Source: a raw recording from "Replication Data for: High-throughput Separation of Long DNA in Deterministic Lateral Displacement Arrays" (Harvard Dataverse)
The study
The authors drive purified, fluorescently stained DNA by pressure through PDMS micropillar arrays (deterministic lateral displacement, which sorts by size) and ask how DNA length, concentration and flow speed affect its sideways position. There are no cells or enzymes.

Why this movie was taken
It is one of a series at different pressures and lambda concentrations, imaged at inlet or outlet to measure lateral distributions of long and short DNA. Here phage lambda DNA (48.5 kbp, 117 µg/mL) is mixed with a 0.25-10 kbp ladder (100 µg/mL). The sample enters along one side, beside DNA-free buffer. Two panels show the same outlet region simultaneously through a colour splitter, not registered: left lambda (YOYO-1), right ladder (YOYO-3); sides and dyes are inferred, and bleed-through is uncorrected. Pillars are unstained, pitch about 18 µm, gaps 2.8 µm. Flow is right to left (inferred), about 16 mm/s in the gaps. Widefield, 10x, 1.6 µm/pixel; 220 raw frames 51.7 ms apart (50 ms exposure), from 4.29 to 15.63 s of a 20 s recording; flow start unknown. Moving DNA is motion-blurred and apparent motion may be aliased. Contrast is fixed separately per panel, so their brightness cannot be compared.

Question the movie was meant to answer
Where across the outlet does each DNA sample lie at this pressure and concentration, and is that steady over time?

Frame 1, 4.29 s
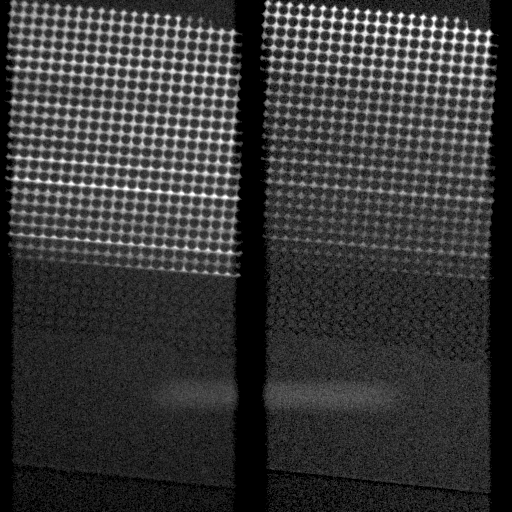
Two sets of purified DNA are being pushed through a forest of unstained pillars, with only flow, collisions and the molecules' own elasticity acting on them. In this kind of sorter, small objects normally weave between pillars with the average flow, while objects above a critical size are bumped along the tilted rows. DNA complicates that rule: a long coil can stretch under shear, and at this concentration lambda coils probably overlap, so neighbours may deflect or entangle one another. The experiment asks where lambda and the short ladder leave the array, and whether those positions hold.

At this moment lambda already occupies a broad band, from the upper edge of the array across more than twenty rows, ending abruptly beside dark, apparently DNA-free lanes. Within the band it is unevenly shared, with a few lanes carrying much more lambda along the rows, and the outermost lanes dim downstream. The ladder is densest near the upper edge and thins across the array, as expected if that is the sample side and short fragments are displaced little. Its faint outer lanes match lambda's brightest, so they may be bleed-through. One exposure averages molecules crossing the whole view, so conformation and steadiness remain unknown.

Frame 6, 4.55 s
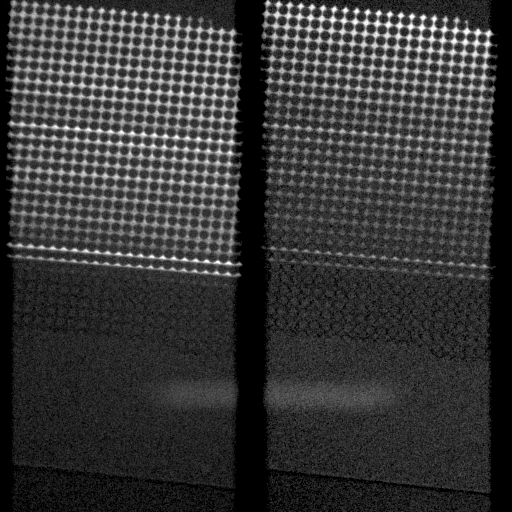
Lambda is not held in fixed lanes. It keeps the same overall band, but the rows carrying most of it change within a few exposures. The strong mid-band lanes fade by 4.45 s, and at 4.50 s a different lane nearer the sample side lights up along the whole view. At the outer edge, the dominant lane switches one row outward at 4.45 s, then it and its outermost neighbour strengthen and stay lit to 4.55 s, so the dim downstream end there was transient.

At this speed molecules probably cross the view within an exposure or two, so lanes lasting longer are streams of successive molecules, and their switching is probably set upstream. Crowded, stretched coils may interact elastically and destabilise the flow, as reported for concentrated DNA in pillar arrays, but uneven supply could also contribute.

The ladder's broad gradient barely changes. Its faint lines move with lambda's new bright lanes, which strengthens the case for bleed-through, though shared transport remains possible.

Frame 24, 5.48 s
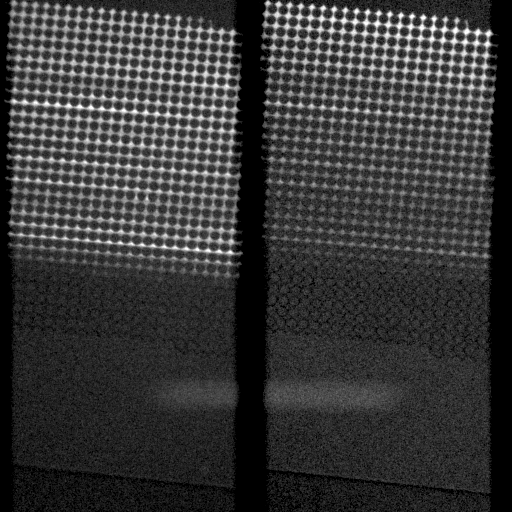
Lambda keeps reshuffling among rows inside a band whose overall position holds. Its heavy outer stream persists at 4.70 s, but by 4.86 s the edge rows have dimmed and a mid-band row carries the strongest stream. The outer stream is back in its old row by 4.97 s and again at about 5.2 s, then moves one row nearer the sample side by 5.33 s. There it weakens briefly and is strong again at 5.48 s, with only dim rows beyond it. The outer limit thus wavers by a row or two both ways, with no steady drift.

Each strong stream keeps to one row across the view, so the switching is probably decided upstream. It does not by itself show bumping: the view spans only about twenty pillars, and with a row shift of 1/50 unbumped DNA would mostly stay in its row too.

Ladder and lambda enter as one mixture, total lambda varies by only about 3%, and the ladder's broad gradient barely changes, which argues against large swings in sample supply. Elastic interactions among crowded, stretched coils become more likely, though clumped lambda entering unevenly is not excluded. The ladder's faint lines follow lambda's bright rows, by bleed-through or by real DNA or dye travelling with lambda.

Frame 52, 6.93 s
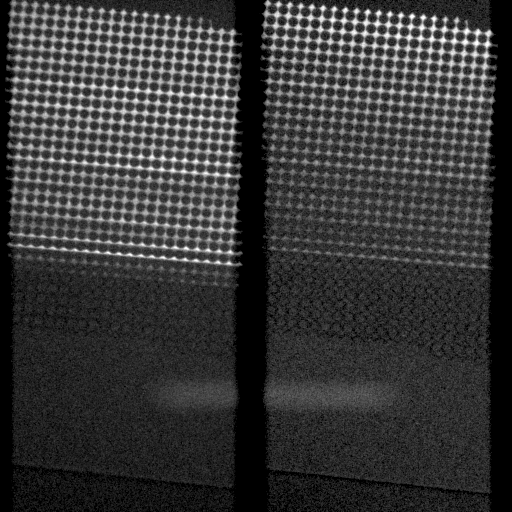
Lambda keeps reshuffling, but its heaviest outer stream returns repeatedly to two neighbouring rows just inside the DNA-free buffer. By 5.74 s one outer row carries a dominant stream, one row beyond its 5.48 s position. By 5.95 s that row has dimmed and the heavy stream runs about five rows nearer the sample side, yet dim lambda still reaches the usual edge. So the dense stream shifted without the whole band retreating, which argues against a simple sideways swing of the sample-buffer boundary.

By 6.21 s the same outer row is strong again, with a faint stream two rows beyond it. It does not stay lit: it dims by 6.31–6.36 s, shares the lead with the row just inside at 6.57–6.67 s, and falls behind that row at 6.88 s before both are strong at 6.93 s. The outer rows may collect lambda displaced furthest by bumping, with upstream crowding or elastic interactions intermittently changing how much arrives; uneven lambda supply remains possible.

The ladder's gradient holds, and its faint lines still copy lambda's bright rows. Average positions look stable, then, but lambda's row-by-row distribution does not.

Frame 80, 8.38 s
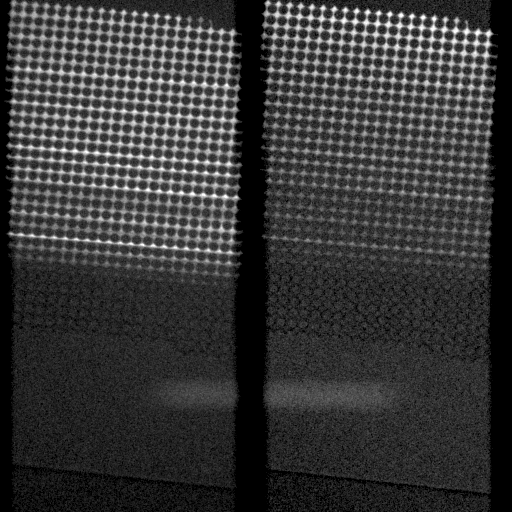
Lambda's heavy outer flow uses a set of about three neighbouring rows, and in this interval it reaches its furthest outward so far. By 7.19 s a modest outermost stream lies one row further toward the buffer than at 6.93 s, with depleted rows just inside. By 7.40 s lambda is back in the 6.93 s row, and by 7.66 s the outermost row is strong again. Around 8.02 s, and again at 8.17–8.22 s, lambda lights the row beyond that as well, normally almost empty, while several rows inside stay strong too. By 8.38 s the outer stream runs one row nearer the sample side than at 6.93 s.

Outward excursions therefore do not always empty the rows inside: those rows are depleted at 7.19 s but filled at 8.22 s. That is not how a fixed stream hopping sideways, or a rigid swing of the boundary, would behave. Unequal loading of separate rows upstream, as crowded, stretched coils deflect one another elastically, would fit; clumped supply remains possible. The row just outside the main stream at 8.38 s is emptying, having been as bright as its neighbours one exposure earlier and brighter downstream, as the tail of a departing group should be.

The ladder's gradient again holds beneath its copied lines, so short DNA's average path is apparently little disturbed.

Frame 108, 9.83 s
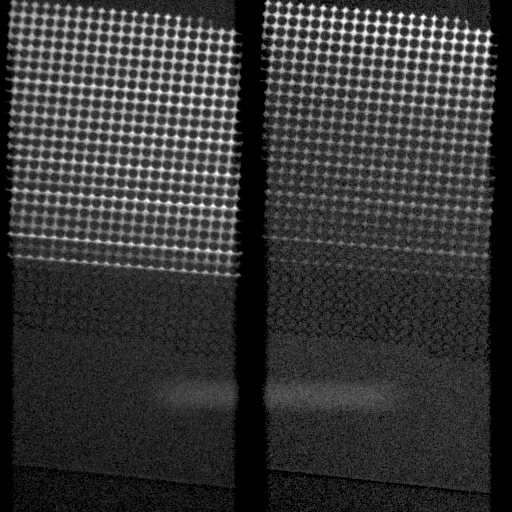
Lambda's outer flow can split into separate streams with a depleted row between them. By 8.64 s the heavy outer stream has weakened, and by 8.85 s the strongest outer stream runs about two rows nearer the sample side. At 8.95–9.00 s the row just outside the 8.38 s row briefly carries the strongest outer stream, and by 9.11 s lambda shares that row and the 8.38 s row about equally. From 9.16 s to about 9.4 s that middle row is nearly empty while the rows either side of it are lit, the outermost one at times the brighter. The middle row fills by 9.47–9.57 s and has emptied again at 9.83 s.

A swing of the sample-buffer boundary, or simple sideways spreading, would hardly skip a row for five exposures. Lambda is probably loaded into discrete rows upstream. The gap stays clear across the view, as bumping would ensure, although over so few pillars unbumped DNA would mostly stay in its row too. Elastic deflection among crowded coils fits; clumped supply remains possible.

The ladder's gradient holds, with faint lines copying lambda's outer streams.

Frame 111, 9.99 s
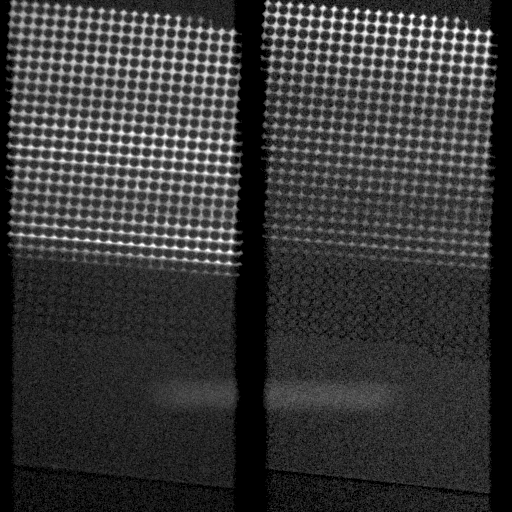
Lambda's split outer flow collapses within about 0.15 s. The stream beyond the depleted row weakens by 9.88 s and is only a dim trail by 9.93 s, while the inner stream strengthens and persists. By 9.99 s lambda also brightens the row just inside it, and the depleted row begins to fill, bright upstream but fading downstream. A fresh batch of molecules probably entered that row partway through the exposure, since crossing takes about one exposure. This supports switching set upstream and the inferred flow direction, though lambda leaking into neighbouring rows could look similar.

Mid-band lambda changes too: one strong row at 9.93 s becomes a cluster of bright rows at 9.99 s. Streams thus gain and lose lambda separately, as expected if crowded coils deflect one another elastically; clumped supply is still not excluded.

The ladder's broad gradient holds, and its faint lines again follow lambda's outer streams, consistent with bleed-through.

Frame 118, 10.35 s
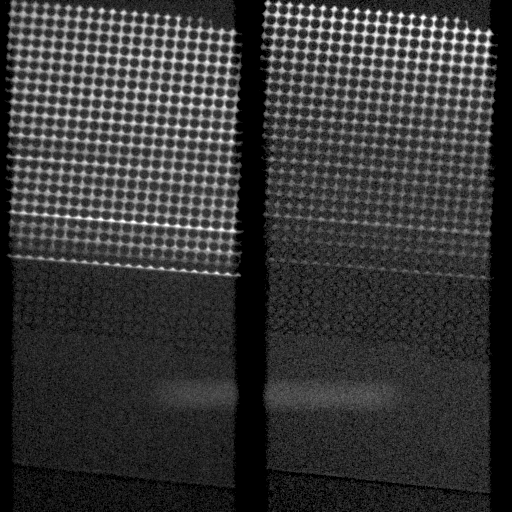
Lambda's outer flow reorganises completely in about 0.35 s. The row that was filling at 9.99 s carries the main outer stream along its whole length by 10.09 s and peaks at 10.14 s, which supports a fresh batch arriving from upstream. The neighbouring row just inside dims meanwhile, then takes the lead by 10.19 s. All the outer rows have faded by 10.30 s, leaving dim lambda at the usual edge, while mid-band streams come and go. At 10.35 s two sharp streams span the view: one in the outermost occupied row and one four rows further in, with three weaker rows between.

Both streams appear within one exposure interval in well-separated rows, so gradual sideways migration in view cannot explain them. Coherent groups of lambda probably reach them from upstream, where elastic interactions or entanglement may bundle crowded coils; concentrated DNA is known to gather into dense, stretched waves in pillar arrays (PMC10603618). Clumped supply remains possible. Each group then keeps its row across the view, as it would over so few pillars whether bumped or not.

The ladder's broad gradient holds, with two faint lines copying lambda's new streams, as bleed-through or shared transport would produce.

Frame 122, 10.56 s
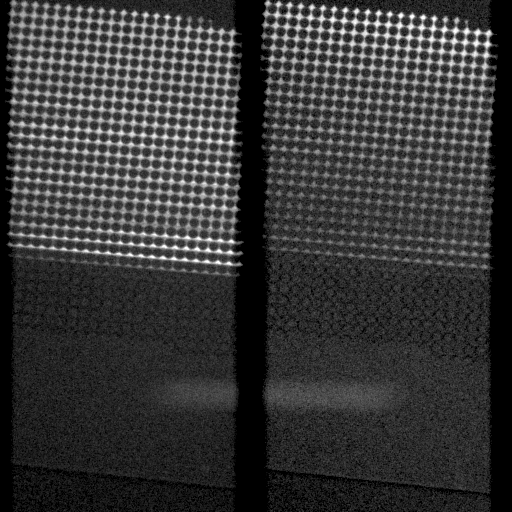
Lambda's paired streams break up independently, and a new pair forms within about 0.2 s. The inner stream weakens by 10.40 s and has lost its prominence by 10.45 s, while the outermost row stays lit between depleted rows and the buffer. By 10.50 s that row is fading and the two rows just inside it are filling, the inner one brighter upstream. By 10.56 s both carry strong streams across the view, leaving only dim lambda outside them. Meanwhile, mid-band streams strengthen at 10.45–10.50 s, then even out.

A single pulse in total lambda supply would not make neighbouring streams rise and fall on different schedules. Row choice is probably set upstream, where crowded, stretched coils may deflect or entangle one another; unevenly placed clumps in the supply could do the same. The inward shift is another reversible step within the usual outer set of rows.

The ladder's gradient holds, and its faint lines move to lambda's new rows, again consistent with bleed-through.

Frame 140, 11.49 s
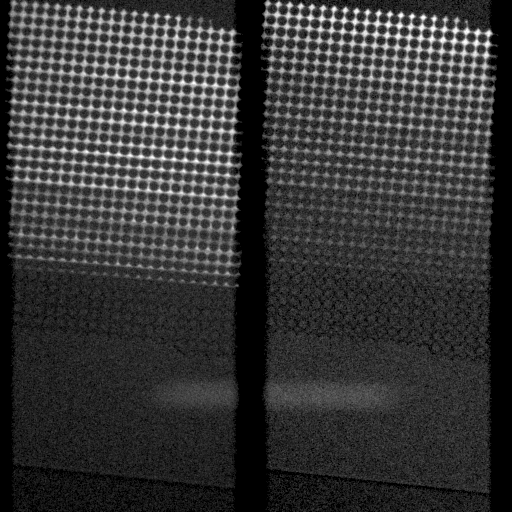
Lambda's outer rows fill and empty repeatedly, ending in a brief dip. The row just inside the 10.56 s pair's outer row holds the strongest stream at 10.60–10.66 s. By 10.71 s the outermost row has joined it as an equal, with one depleted row between. Lambda is back in both rows of the 10.56 s pair at 11.02 s, then fills three adjacent outer rows by 11.33 s. At 11.49 s these have dimmed and the brightest rows lie about six rows nearer the sample side.

The dip is partial: the outer six rows still hold about three quarters of their usual signal, much as in earlier dips such as 9.67 s. Dim lambda still reaches the edge, and a faint stream enters two rows beyond the 10.56 s main row, fading downstream. The band has not retreated, which again argues against a swing of the sample-buffer boundary. Crowded or entangled lambda upstream may have loaded these rows less for a moment, but uneven supply could look the same.

The ladder stays densest on the sample side, and its faint outer signal drops with lambda's. Its fluctuations per unit of lambda grow almost twofold from the edge toward the sample side, which one fixed leak between panels would not produce, so some short DNA probably shares lambda's streams.

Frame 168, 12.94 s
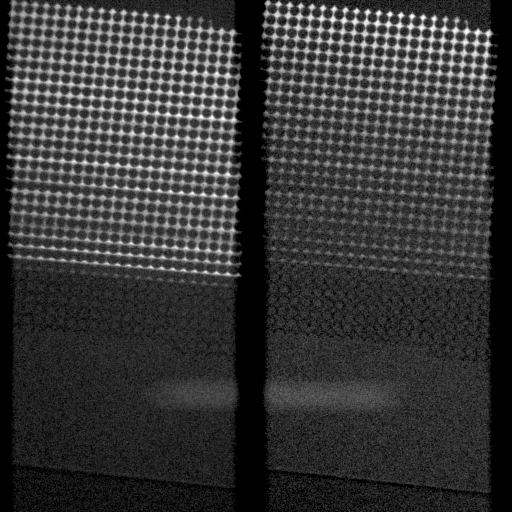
Lambda's dip at the edge lasts barely an exposure: by 11.54 s two outer rows are bright again. By 11.75 s it fills four neighbouring outer rows, the innermost brightest, with depleted rows separating them from the mid-band. These streams fade by 11.95–12.00 s. By 12.21 s one stream stands alone near the buffer, in the row just beyond the 10.56 s main row, with several depleted rows inside it. At 12.26 s even that has nearly gone, and the three outermost usual rows together hold under half their average signal, the emptiest so far. By 12.47 s lambda also fills the two rows just inside, and again the row four in that was brightest at 11.75 s. The row just inside the outer stream is briefly ahead at 12.68 s, and both are strong by 12.94 s, with a faint trail beyond.

Lambda thus re-enters the same few rows in changing combinations. The pillar rows probably fix the available paths, while crowding or elastic interactions upstream set how many molecules take each; clumped supply remains possible. Streams commonly last only one to three exposures, so these snapshots miss many switches.

The ladder keeps its gradient, and its faint outer lines copy lambda's rows, so short DNA's own outer limit stays uncertain.

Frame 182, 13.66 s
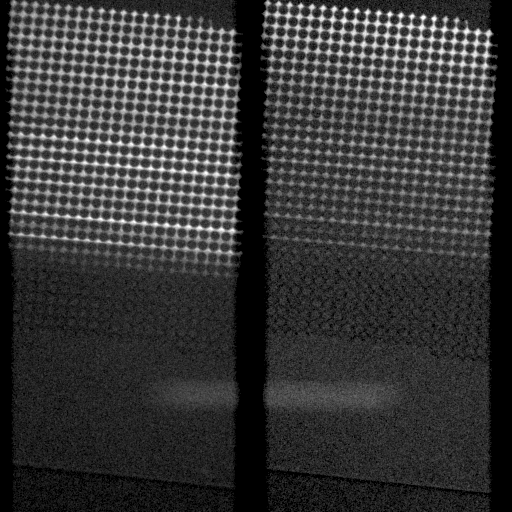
Lambda's outer flow steps inward, nearly empties the edge, and settles into a stream four rows in with a weaker partner. By 13.04 s the outer row of the 12.94 s pair dims downstream while the row two further in strengthens, but at 13.09–13.14 s lambda again fills several outer rows together. The outer row brightens upstream at 13.30 s, yet by 13.40 s it holds only dim lambda, so that refill was probably a short-lived group of molecules.

From 13.40 s the row four in from the 12.94 s edge leads, and at 13.45 s the three outermost usual rows together hold only about half their average signal. At 13.50 s lambda nonetheless flickers into the row beyond the usual edge, so some molecules still take the most displaced paths. By 13.66 s the rows two and four in are both strong, with a weaker row between and a dim fringe outside. Mid-band lambda meanwhile goes from a few sharp streams at 13.56 s to several bright rows at 13.66 s.

Crowded or entangled coils upstream probably changed how many molecules reach each row; clumped supply remains possible. The ladder keeps its gradient, and its faint outer lines move inward with lambda's, by bleed-through, shared transport or both.

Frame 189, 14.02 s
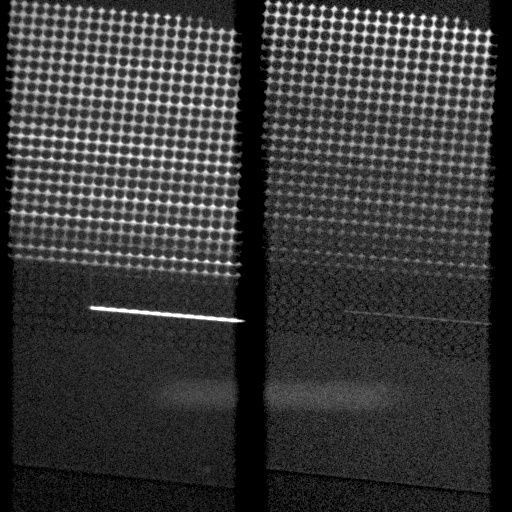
A very bright object passes through the normally DNA-free lanes at 14.02 s, about four rows beyond lambda's edge. It is probably a compact clump of stained DNA, since a single blurred lambda coil should be far dimmer, though a dye-laden particle is possible. Its track follows one row for about 13 pillars and implies at least about 5 mm/s; at a row shift of 1/50, that is too short to tell bumping from ordinary flow. Travelling the other way, it should have appeared downstream at 13.97 s, so its absence then supports the inferred flow direction. Clumps therefore probably exist, but this one does not resemble the recurring streams.

Lambda itself steps outward again. The 13.66 s pair persists to 13.82 s, and at 13.92 s the row just beyond the pair fills as well. The outer rows dim by 13.97 s, while mid-band rows strengthen. By 14.02 s the two rows beyond the pair are filled, with the pair's outer row now depleted and its inner row still strong.

The ladder panel shows a faint copy of the track, no more than about an eighth as strong. Lambda's outer streams are copied at about a third, so if the object carries only lambda's dye, bleed-through is real but too weak to explain their copies alone. Ladder DNA, or its dye moved onto lambda, probably travels with the streams.

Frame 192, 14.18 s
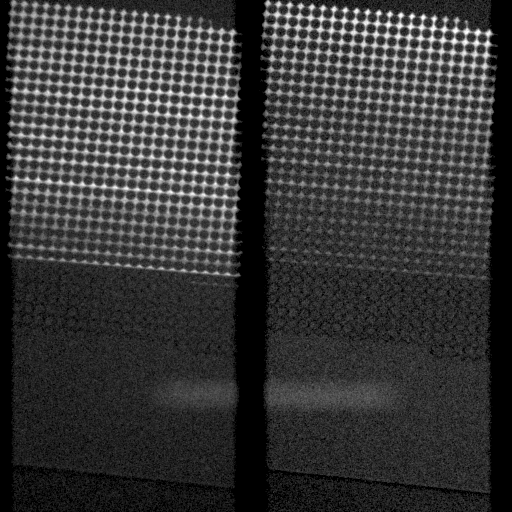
The bright object completes its crossing, and this settles the flow direction. By 14.08 s its track resumes in the same row, within about one pillar of where it ended at 14.02 s, then runs out of the downstream side. The small break matches the brief pause between exposures and suggests roughly 10 mm/s, so molecules moving this fast should cross the view within about one exposure. The object, probably a compact DNA clump or a particle, runs parallel to the pillar rows throughout, as something bumped should, although the view is too short to exclude an unbumped path. Lambda leaves no lasting stream in its wake.

Lambda's outer pair strengthens to 14.13 s, with depleted rows just inside. By 14.18 s the inner row has dimmed, while the outermost stays brighter upstream, and a short faint streak enters one row beyond, probably a few molecules arriving late in the exposure. Mid-band lambda shifts from several bright rows to one sharp stream about seven rows in, so row supply is still changing upstream. The ladder's gradient holds, with lambda's streams faintly copied.

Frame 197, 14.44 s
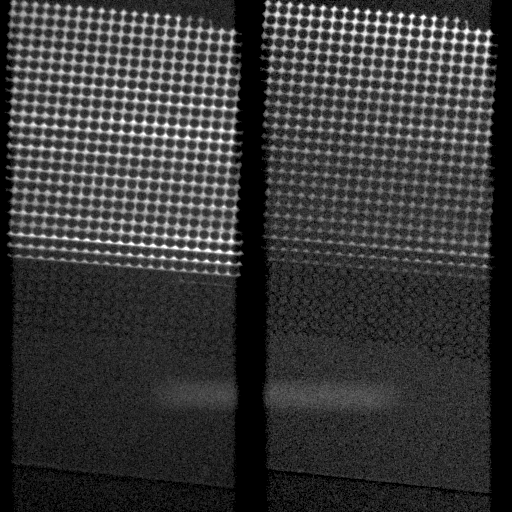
Lambda's streams can change strength in neighbouring rows and recover within about a tenth of a second. The row two in from the outermost fills by 14.23 s and dominates by 14.34 s, with little lambda between it and the dim edge. At 14.39 s it loses about a quarter of its signal, and the row four in is the strongest outer stream. By 14.44 s the row two in is fully strong again, joined by the row one in, while the outermost row stays occupied throughout.

A brief brightening can thus be one passing group, roughly half a millimetre long at the speed of the earlier bright object. Since stretched, stained lambda is only about 20 µm long, such a group must contain many molecules in succession, so row loading is probably collective and set upstream. Elastic or entangled crowding fits; clumped supply remains possible.

Mid-band, the single sharp stream has gone by 14.23 s and other rows take its place. The ladder's gradient holds, its faint lines copying lambda's changes, by bleed-through, shared transport or both.

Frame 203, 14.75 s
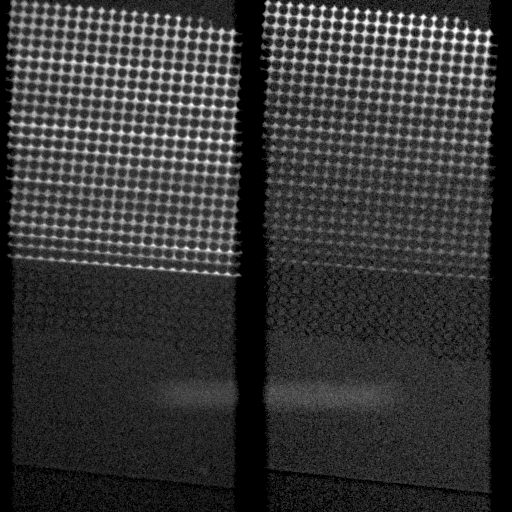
Lambda's outermost stream steps in, splits, moves out and returns, ending in the row it occupied at 14.44 s. By 14.49 s the two rows just inside share the lead, leaving only a dim fringe outside. At 14.54 s lambda begins refilling the outermost row, brighter upstream. By 14.59 s that row is lit along its length, as is the row two in, with a depleted row between: the filling expected when a new group of molecules arrives from upstream.

Lambda reaches one row further out at 14.65 s, but that row is dim again by 14.70 s. By 14.75 s the outermost usual row stands out against the buffer, while the row two in is about as bright but mainly upstream. Mid-band, one sharp stream at 14.54 s gives way to several in other rows.

The edge thus fluctuates without net drift, consistent with fixed paths along the rows fed variably by crowded or entangled coils upstream; clumped supply remains possible. The ladder's gradient holds, and its faint lines copy lambda's outermost and mid-band streams.

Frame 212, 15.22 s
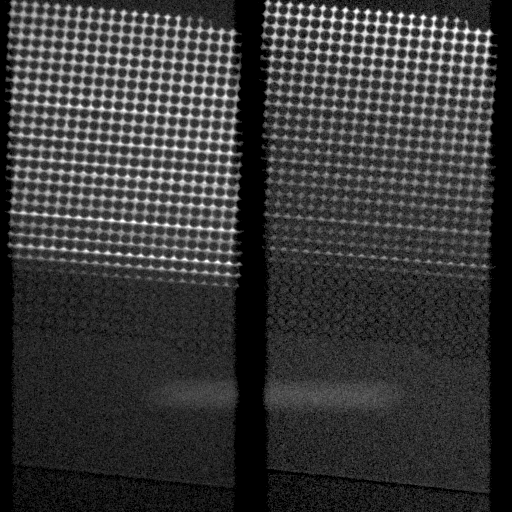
Lambda's outer rows dim and refill twice in under half a second, each time with two well-separated streams. By 14.85 s the outermost stream has faded, and lambda in the row two in has lost its usual upstream excess, probably because a group is leaving, while a few rows further in strengthen. At 14.91 s the old edge row and the row four in brighten upstream. By 14.96 s both are lit along the view, with three weaker rows between, the same spacing as at 10.35 s.

By 15.06 s lambda is again strongest mid-band, though the edge row stays partly lit. The row four in then refills, now with the row one in from the edge, and both span the view at 15.22 s. A few molecules enter one row beyond the edge but fade downstream, as they usually do there: some probably slip back toward the sample side within the view.

Groups can thus reach separate rows together, but over the movie so far the edge row and the row four in rise and fall independently, so the pairing may be chance. Nor does the mid-band gain when the outer rows lose, so lambda is not simply swapping between them here. Elastic crowding upstream could load rows unevenly; so could clumped supply. The ladder's gradient holds, its faint lines copying both streams.

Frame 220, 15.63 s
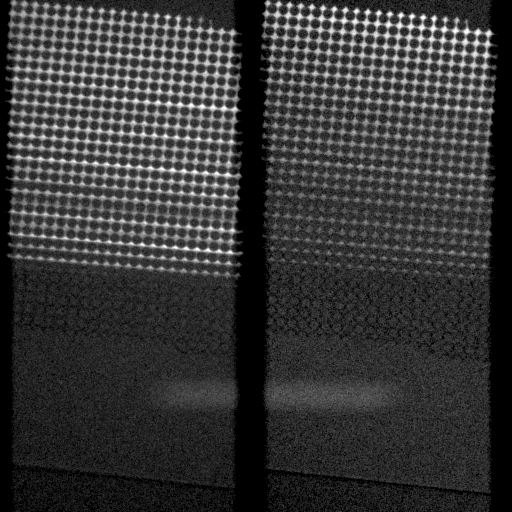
Lambda keeps redistributing among rows to the end of the recording. By 15.27 s the stream four rows in has faded, while the row one in stays strong and the edge row fills. At 15.37 s those two outer rows are about equal near the buffer, the edge row brighter upstream, with depleted rows inside them and strong mid-band streams. Both are strong at 15.47 s, and at 15.52 s the row one in peaks while lambda reaches one row beyond the usual edge. By 15.63 s the lead has jumped to the row two in, leaving weaker lambda in the two outer rows, so the edge itself has not retreated.

Over these 11 s, then, lambda keeps a broad band whose outer limit wavers by a row or two without net drift, but its distribution within the band never settles. Collective crowding, elastic interaction or entanglement upstream remains the likeliest cause; coil shape is unresolved, and clumped supply is not excluded. Short DNA stays densest on the sample side, with its outer limit obscured because its panel copies lambda's streams, partly by bleed-through.

